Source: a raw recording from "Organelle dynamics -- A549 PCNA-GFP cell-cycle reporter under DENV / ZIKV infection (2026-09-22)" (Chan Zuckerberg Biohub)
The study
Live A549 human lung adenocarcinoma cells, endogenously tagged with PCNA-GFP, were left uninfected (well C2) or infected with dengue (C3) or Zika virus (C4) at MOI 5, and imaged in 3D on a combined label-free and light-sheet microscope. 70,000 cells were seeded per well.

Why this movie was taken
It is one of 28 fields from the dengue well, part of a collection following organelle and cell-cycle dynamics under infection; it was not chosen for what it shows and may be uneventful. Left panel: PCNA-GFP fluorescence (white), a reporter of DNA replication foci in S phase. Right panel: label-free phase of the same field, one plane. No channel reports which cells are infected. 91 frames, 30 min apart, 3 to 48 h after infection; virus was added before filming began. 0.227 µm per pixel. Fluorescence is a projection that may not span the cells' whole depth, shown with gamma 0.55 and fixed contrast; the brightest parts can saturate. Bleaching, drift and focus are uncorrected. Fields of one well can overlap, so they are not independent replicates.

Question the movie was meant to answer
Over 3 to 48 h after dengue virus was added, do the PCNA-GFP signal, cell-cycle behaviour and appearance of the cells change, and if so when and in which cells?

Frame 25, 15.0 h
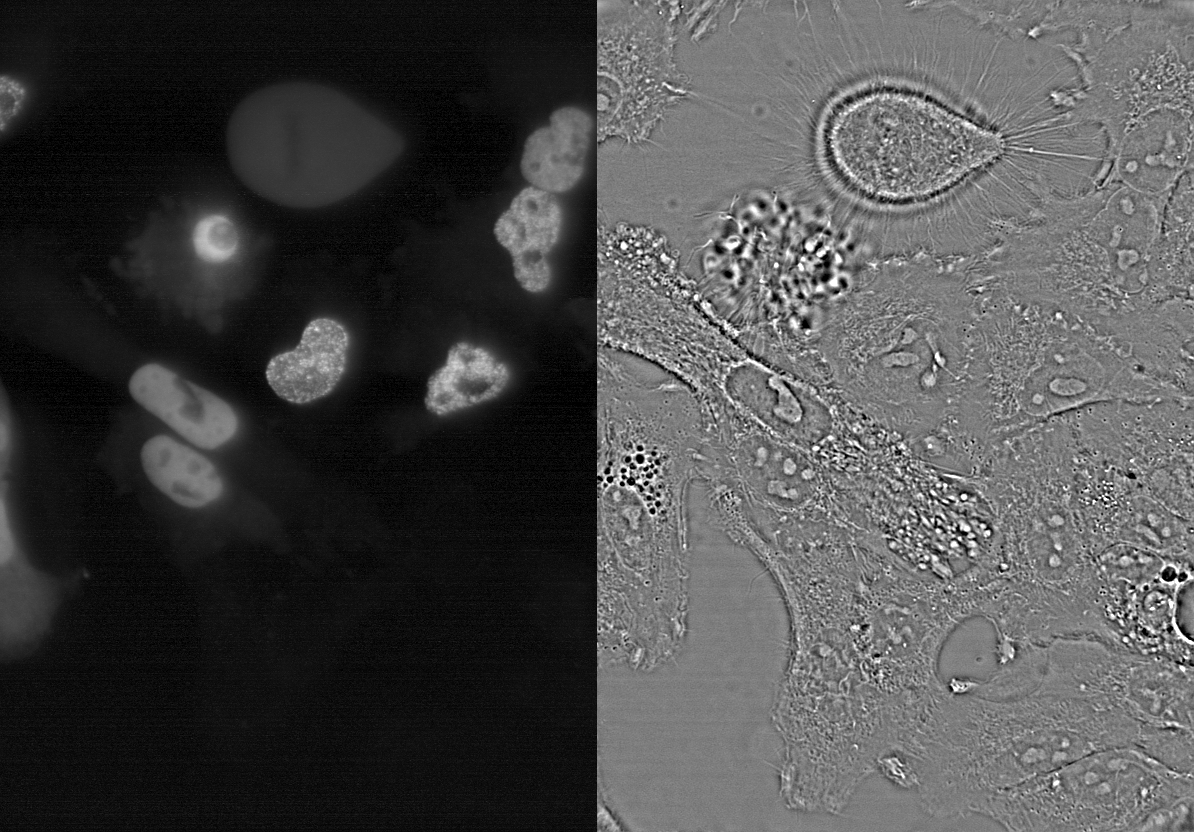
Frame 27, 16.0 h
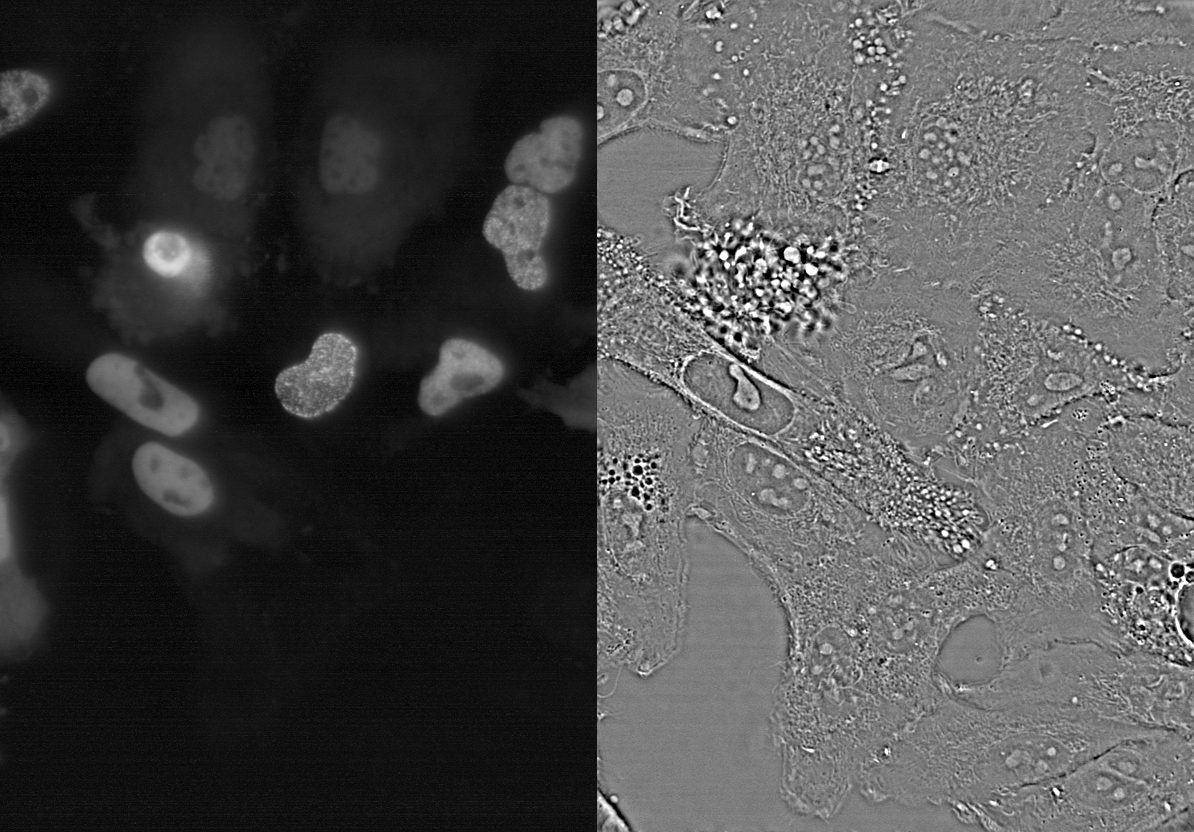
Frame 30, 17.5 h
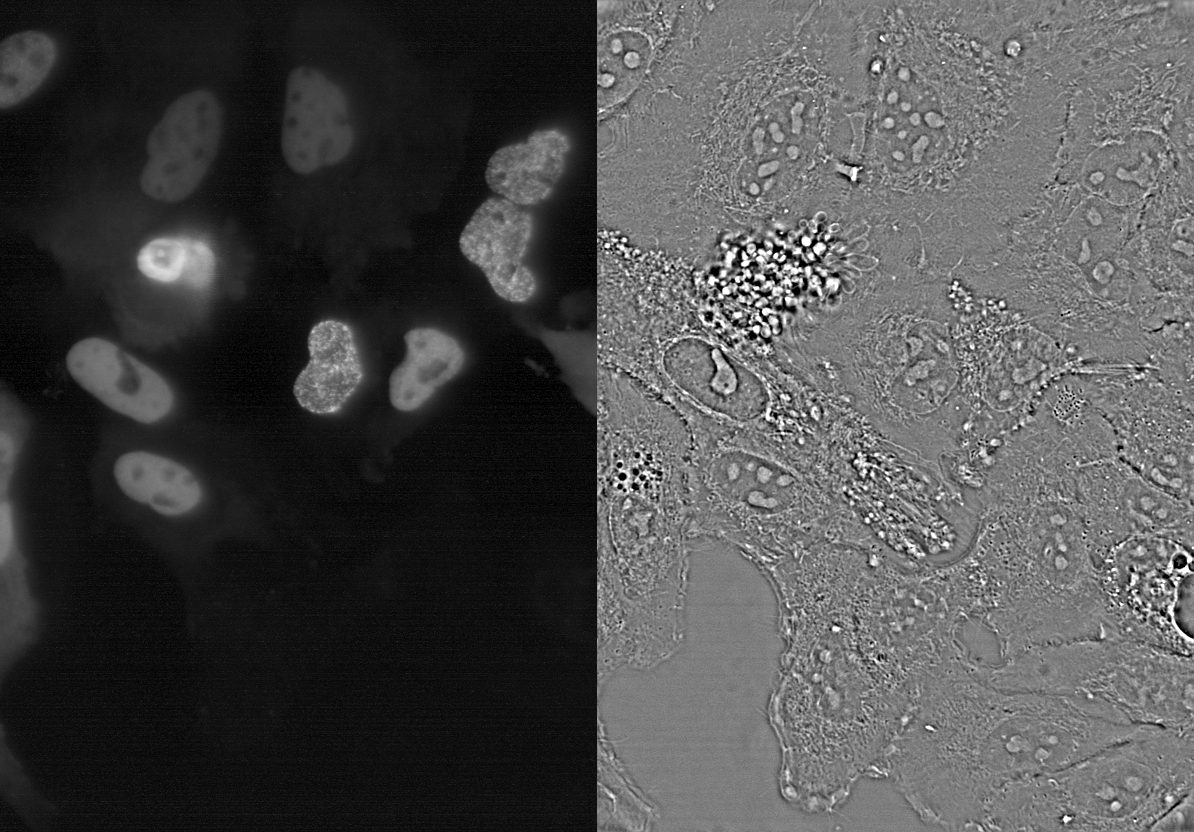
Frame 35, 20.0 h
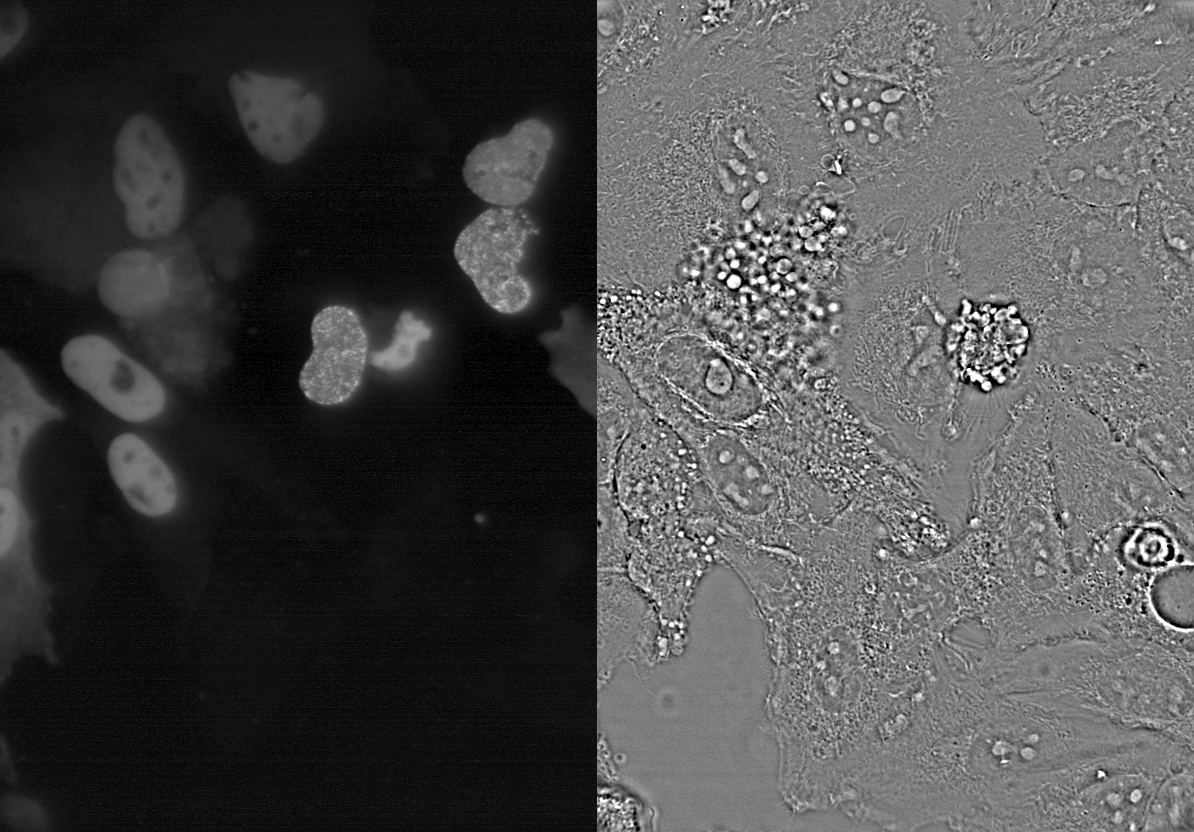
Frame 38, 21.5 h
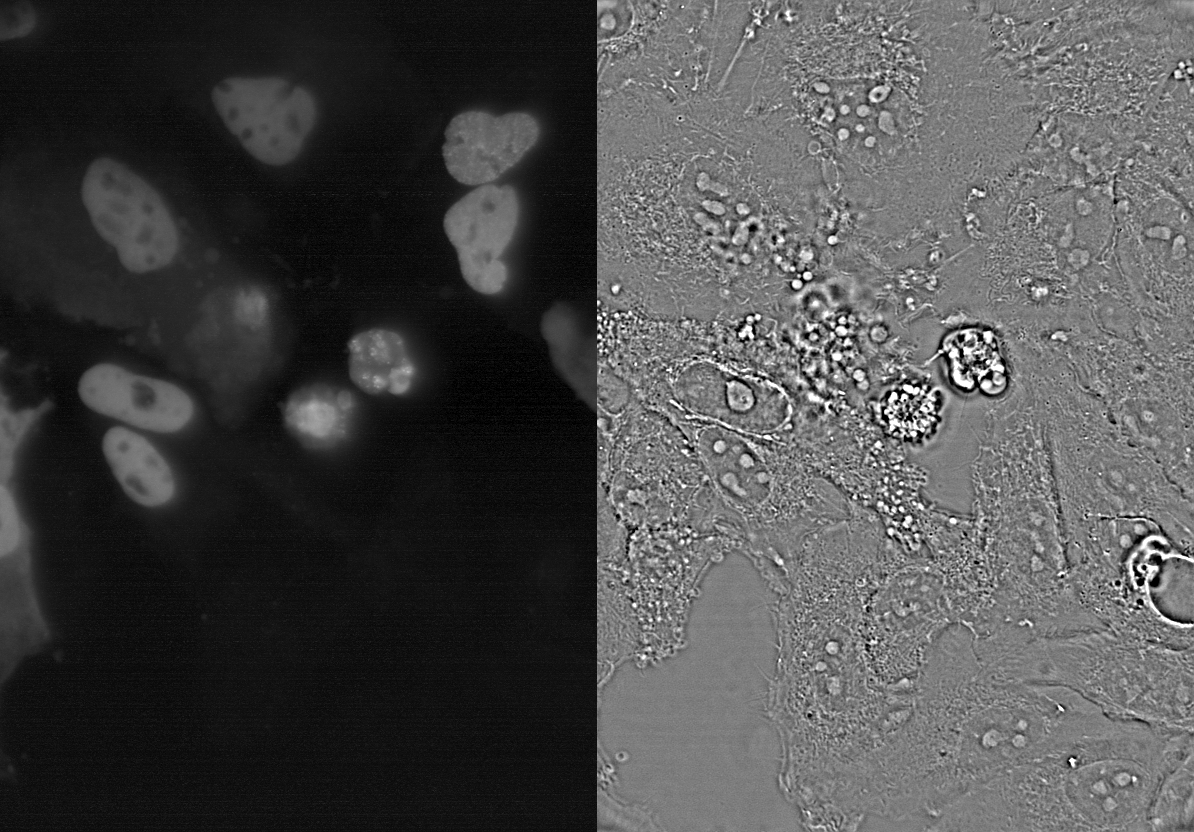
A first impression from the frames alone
Replication foci switch off and back on in the same nuclei, sometimes repeatedly. Seen: the nucleus above the lobed one smooths at about 15-16 h, refocuses by 17.5 h, smooths near 20-21 h and refocuses by 22-23 h. The kidney-shaped nucleus smooths at 18-19.5 h and is focal at 20 h. The lobed nucleus smooths at 20.5-21.5 h, refocuses by 22 h, smooths at 25-28 h, refocuses by 28.5-31 h and smooths again by 34.5-36 h. Other nuclei keep sharp outlines or foci meanwhile. Known: a normal S phase keeps PCNA focal until replication ends, so repeated whole-nucleus loss is unusual. Earlier comparison with uninfected fields found only one brief lapse. Inference: reversible clamp unloading under nucleotide, translation or checkpoint stress, or intermittent repair loading.

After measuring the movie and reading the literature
Dengue-well nuclei lose and regain DNA-copying spots
In four nuclei (and weakly in a fifth) from a dengue-treated well, the spots that mark DNA copying disappeared for one to several hours and came back without cell division; this was not seen in three uninfected fields, but whether the virus causes it is untested.

The tests that would show cause and mechanism (a DNA-synthesis label, fork-damage stains, a viral stain, z-stacks, repeat wells) are not in these files. What follows is a confirmed observation with an untested cause.

PCNA is the sliding clamp of DNA replication. In normal S phase its foci coarsen, vanish once, and mitosis follows. In this dengue-well movie three nuclei depart from that. The kidney-shaped one loses its foci at 18.0-19.5 h, is focal at 20 h, then dies. The one above the lobed nucleus is smooth at 15-16 h, focal from 16.5 h, smooth from 20 h, weakly focal at 22 h and dying at 23 h. The lobed one is smooth at 20.5-21.5 h, focal to 24.5 h, smooth at 25-28 h, focal again to about 33 h, and dies by 38 h. Mean nuclear signal hardly changes while the focal index falls about two- to fourfold. Nucleoli stay sharp and another nucleus is focal in the same frame, so focus and bleaching are poor explanations. The reduced projection may hide small foci: smooth means unresolved.

Across two dengue fields I count 7 events in 5 nuclei, 5 clear and 2 weak; only the lobed nucleus returns clearly twice. One Zika field has one brief clear event. Three uninfected fields have none among 42 flagged switch-offs; the apparent returns were mitosis plus a daughter, or fresh S entry. Not every control switch-off was checked by eye.

The best reading is that PCNA leaves replication sites and reloads because replication pauses or slows. Hydroxyurea causes this in live cells, reversibly (PMC11765805). Dengue and Zika stress A549 translation (PMC10653888), but some events here precede the reported 24 h peak.

The case for infection is weaker. The main movie was selected for the event. Without it, dengue gives one clear and one weak event in 226 focal nucleus-hours against none in 785, too few to establish an excess. There is one well per condition, and overlap of the dengue fields was not checked. Many switch-offs in virus-treated wells are ordinary S-phase ends, and Zika ones mostly resemble controls. Affected nuclei are large or lobed, although large control nuclei showed no lapse in 110.5 focal hours. Other cells in the main field died too, so death is not specific.

Loss and return under an added inhibitor is known. Loss and return without one, in virus-treated wells, was not found in ten searches. Scoring all 84 fields in 3D with EdU and a viral stain would decide it.

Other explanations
1. Focus or projection artefact (about 5%): against, sharp nucleoli and outlines, focal neighbours in the same frames, steady mean; z-stacks unseen.
2. Foci shrink below resolution rather than unload (about 15%): not excluded; would still be a reversible change within S.
3. Normal S end then a new S phase (about 3%): against, no mitosis, gaps of about 0.5-4 h, no coarse stage. Re-replication is not formally excluded for the lobed nucleus.
4. Repair or aberrant loading rather than replication foci (about 10%): possible for late lobed-nucleus episodes; no EdU.
5. Well, density, health or ploidy difference rather than virus (about 45% as the cause of the excess): one well each. Affected nuclei are large or lobed, though controls gave 110.5 focal h above 4600 px with no lapse, versus 43 h in the two dengue fields.
6. Energy failure in doomed cells (about 25%, overlaps the main reading): all three main cells died; against, the lobed cell recovered twice and lived about 17 h after its first lapse.
7. Identity error (<3%): nuclei followed by eye frame by frame.

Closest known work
Nearest, opened by passages: PMC11765805. Same: PCNA foci vanish and return in the same live cell. Differs: one cycle imposed by adding and washing out hydroxyurea, HeLa, PC3 and DU145, no virus. Left as new: loss and return without an added replication inhibitor, in virus-treated wells, twice clearly in one nucleus.
PMC10653888 (opened by passages): A549 with dengue 4 or Zika, p-eIF2a and, for dengue, translation arrest; no DNA replication, no oscillation found by word search.
PMC5464964 (opened by passages): endogenous PCNA reporter, granularity peaks at the end of S; no mid-S lapse in passages read.
PMC7619400 (opened by passages; otherwise abstract): PCNA/RFC depletion blocks restart without a checkpoint; no live reversible lapse in passages read.
Abstract only: PMC6914801 (ATAD5 removes PCNA at stalled forks), PMC10256180 (parvovirus shortens host forks), PMC9469085 (Neospora, host S-phase arrest).
From memory, untested: oscillating stress granules in hepatitis C infected cells.

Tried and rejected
First parallel segmentation returned nothing; rerun serially. Neither automatic rule found all 5 main events: 4 and 3 were flagged, so counts combine detector and eye, and control events as weak as the upper nucleus's second could be missed. The index can also flag falsely: C_2_0045 f89 is a nucleus still in S. Rejected hits: C_3_0092 f66-74 (dying cell), C_2_0045 f14-29 and C_2_0030 f54-74 and f55-79 (mitosis then a daughter), C_2_0030 f76 (fresh S entry), C_4_0076 f47-58 (cut by the border). Not followed by eye: weaker hits C_3_0092 f38-60 and C_4_0076 f6-8, and most of the 42 control switch-offs (6 viewed in a check, others). The first reader's 'one brief lapse' in uninfected fields was not found in the three opened. Size alone as cause was not supported. Upper and lobed nuclei look like separate cells in phase, and the upper dies alone.

